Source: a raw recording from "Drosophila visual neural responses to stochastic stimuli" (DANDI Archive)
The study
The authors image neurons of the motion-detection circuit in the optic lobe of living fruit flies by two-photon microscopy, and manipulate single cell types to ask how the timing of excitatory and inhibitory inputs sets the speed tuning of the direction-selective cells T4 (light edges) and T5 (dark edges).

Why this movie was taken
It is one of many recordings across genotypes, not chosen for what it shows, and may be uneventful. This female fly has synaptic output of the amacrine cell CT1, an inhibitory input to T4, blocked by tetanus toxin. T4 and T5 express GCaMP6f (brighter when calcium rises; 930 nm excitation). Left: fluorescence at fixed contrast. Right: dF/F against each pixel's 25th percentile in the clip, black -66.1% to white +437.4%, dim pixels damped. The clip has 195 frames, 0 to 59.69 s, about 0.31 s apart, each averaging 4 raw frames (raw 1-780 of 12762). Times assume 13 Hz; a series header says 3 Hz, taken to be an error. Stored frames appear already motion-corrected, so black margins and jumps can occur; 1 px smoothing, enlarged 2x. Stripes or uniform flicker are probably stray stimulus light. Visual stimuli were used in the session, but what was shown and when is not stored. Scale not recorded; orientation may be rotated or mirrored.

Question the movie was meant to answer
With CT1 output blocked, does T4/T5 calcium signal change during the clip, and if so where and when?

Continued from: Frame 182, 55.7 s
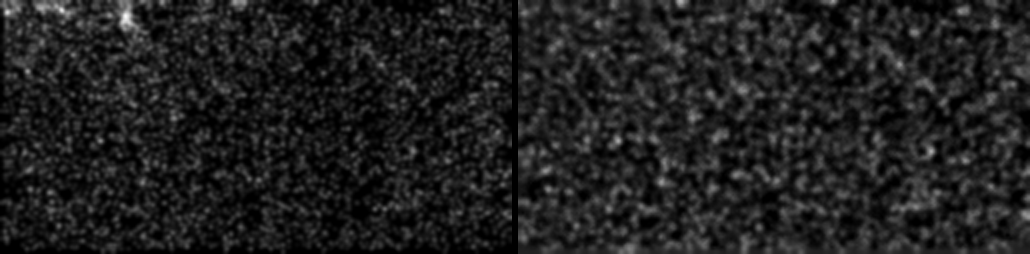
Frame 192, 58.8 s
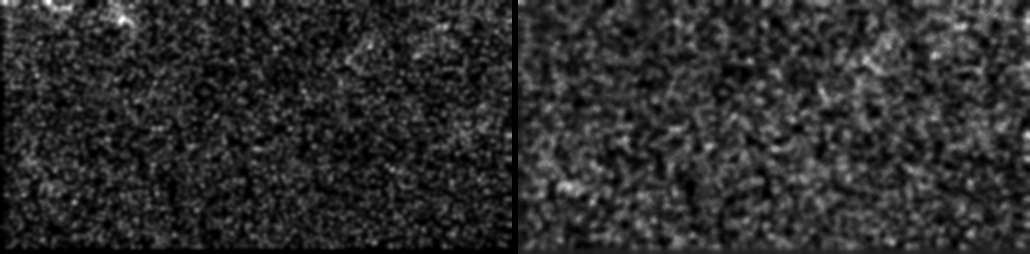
T4/T5 processes begin another weak response after their rest. A faint rise shows toward the far border at 56.9 s. By 57.2 s a patch brightens at the cluster-side border, away from the cluster, and another at the far corner of the cluster's edge, both in fluorescence and dF/F. The border patch is fading by 58.2 s. Meanwhile the far group strengthens by 57.5-57.8 s and creeps inward; by 58.8 s some of its activity lies nearer mid-tissue, with weaker remnants behind.

This slow advance, confined to the far corner, matches the 8.0-10.8 s bout in place and pace, and is unlike the fast sweeps at 33 and 45 s, which crossed the field. The even background glow has been rising since about 56.6 s, as it did from 8 s. A repeat of the same light stimulus about 48.6 s later is therefore likely, with the same cells responding again, though the stimulus itself is not recorded.

A focal shift could contribute to such faint signals, but would not easily explain ordered displacement or the recurrence. The focus below the border patch at 58.8 s may be noise. Activity again stays local despite the CT1 block.

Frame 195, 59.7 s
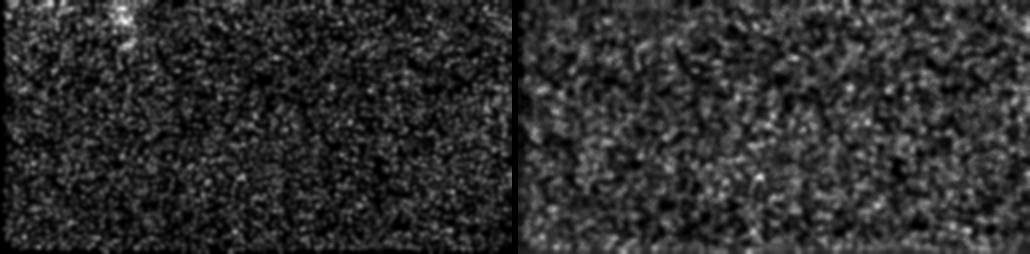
The weak T4/T5 response fades, and the clip ends with the processes near resting calcium. The groups active at 58.8 s are largely gone by 59.1 s, leaving only a compact focus on the far side from the cluster. A faint mid-tissue haze at 59.4 s barely exceeds the frame-to-frame flicker. By 59.7 s no group stands out in fluorescence or dF/F.

Calcium entry has probably stopped in the cells that responded, but the background glow is still well short of its earlier high level. If it is stray display light, a light edge is only part-way across and other columns may yet be recruited: in the first bout the strong sweep began about 3.4 s after the glow started to rise, and only about 3 s have passed here. A registration margin at 59.4 s and the changing cluster show that the brain also moved. Brief brightening along the cluster's edge at 59.1 s may be tissue shifted into view.

Over the minute, T4/T5 calcium rose in brief, local bouts, with sweeps in one direction at 11.4-14.8 and 23.7-26.2 s and in the other at 32.3-35.4 and 44.9-47.4 s, each direction on its own strip. Opposite directions are thus still separated; any effect of the CT1 block remains untested.

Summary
T4 and T5 compute motion direction by combining fast excitation with offset inhibition, and their arrays preserve the map of visual space. An edge crossing the eye should therefore raise calcium in neighbouring columns in turn. Here T4/T5 calcium stayed near rest for almost eight seconds, then a slow local response crept inward from the far corner at 8.0-10.8 s. Four sweeps followed. Those at 11.4-14.8 s (strong) and 23.7-26.2 s (weak) ran obliquely away from the steady bright cluster's side; those at 32.3-35.4 s (strong) and 44.9-47.4 s (moderate) ran back toward it, on a neighbouring, parallel strip. A further strip near the opposite edge was active with them, and one border patch lingered to about 17.5 s. At 56.9-59.1 s the first slow response recurred. Between bouts the processes rested. An even background glow, independent of tissue brightness, rose at about 8-13.5, 32-37.5 and from 56.6 s, and fell at about 21-27 and 45.5-52 s. It is probably stray display light: control flies show it at the same times. Each bout falls largely within one of these changes, so light edges (T4) and dark edges (T5) probably alternated.

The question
Yes: T4/T5 calcium changes with CT1 output blocked, in brief, local bouts. The movie shows when and where clearly for the two strong sweeps, and in consecutive frames also for the weaker ones. In mid-path, calcium stays above half its peak for about 0.3-0.9 s. The only field-wide rise is the glow, which is not calcium. Location is known relative to the cluster and tissue borders; strips separate by direction, but no anatomical layer boundary is visible and T4 and T5 are told apart only by inferred edge polarity. The same measurement of response duration gave medians of about 0.6 s here, 0.6 and 1.2 s in two other CT1-blocked flies, and 0.6 and 0.9 s in two control flies, so there is no consistent lengthening; single clips with different fields and movement cannot establish an effect of the block.

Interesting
First, opposite sweeps use adjacent strips, roughly 6-11% of the imaged width apart, and in each sweep the other direction's strip stays at or close to its quiet level. Neighbouring lobula plate layers for opposite directions (PMC5582866) would explain this, implying that direction separation survives the CT1 block. The separation is fairly certain, the layer identity probable. Test with known edges and anatomical layer markers, comparing tuning with and without CT1 output.

Second, the weak sweeps during falling light follow the strip of the same direction as the strong ones during rising light. T5 and T4 terminals sharing a layer fits well. The polarity is inferred from stray light only; confirm it with the stimulus record. Responses to dark edges are weaker here, perhaps through drive, focus or labelling; repeat with matched contrasts.

Third, the slow far-corner response recurs after about 48.6 s, as does the glow, which suggests a repeating stimulus program. Fairly sure. If so, the next strong sweep was due at about 60.0 s, just after the clip ends; the rest of the recording can test this and give repeats for measuring variability.

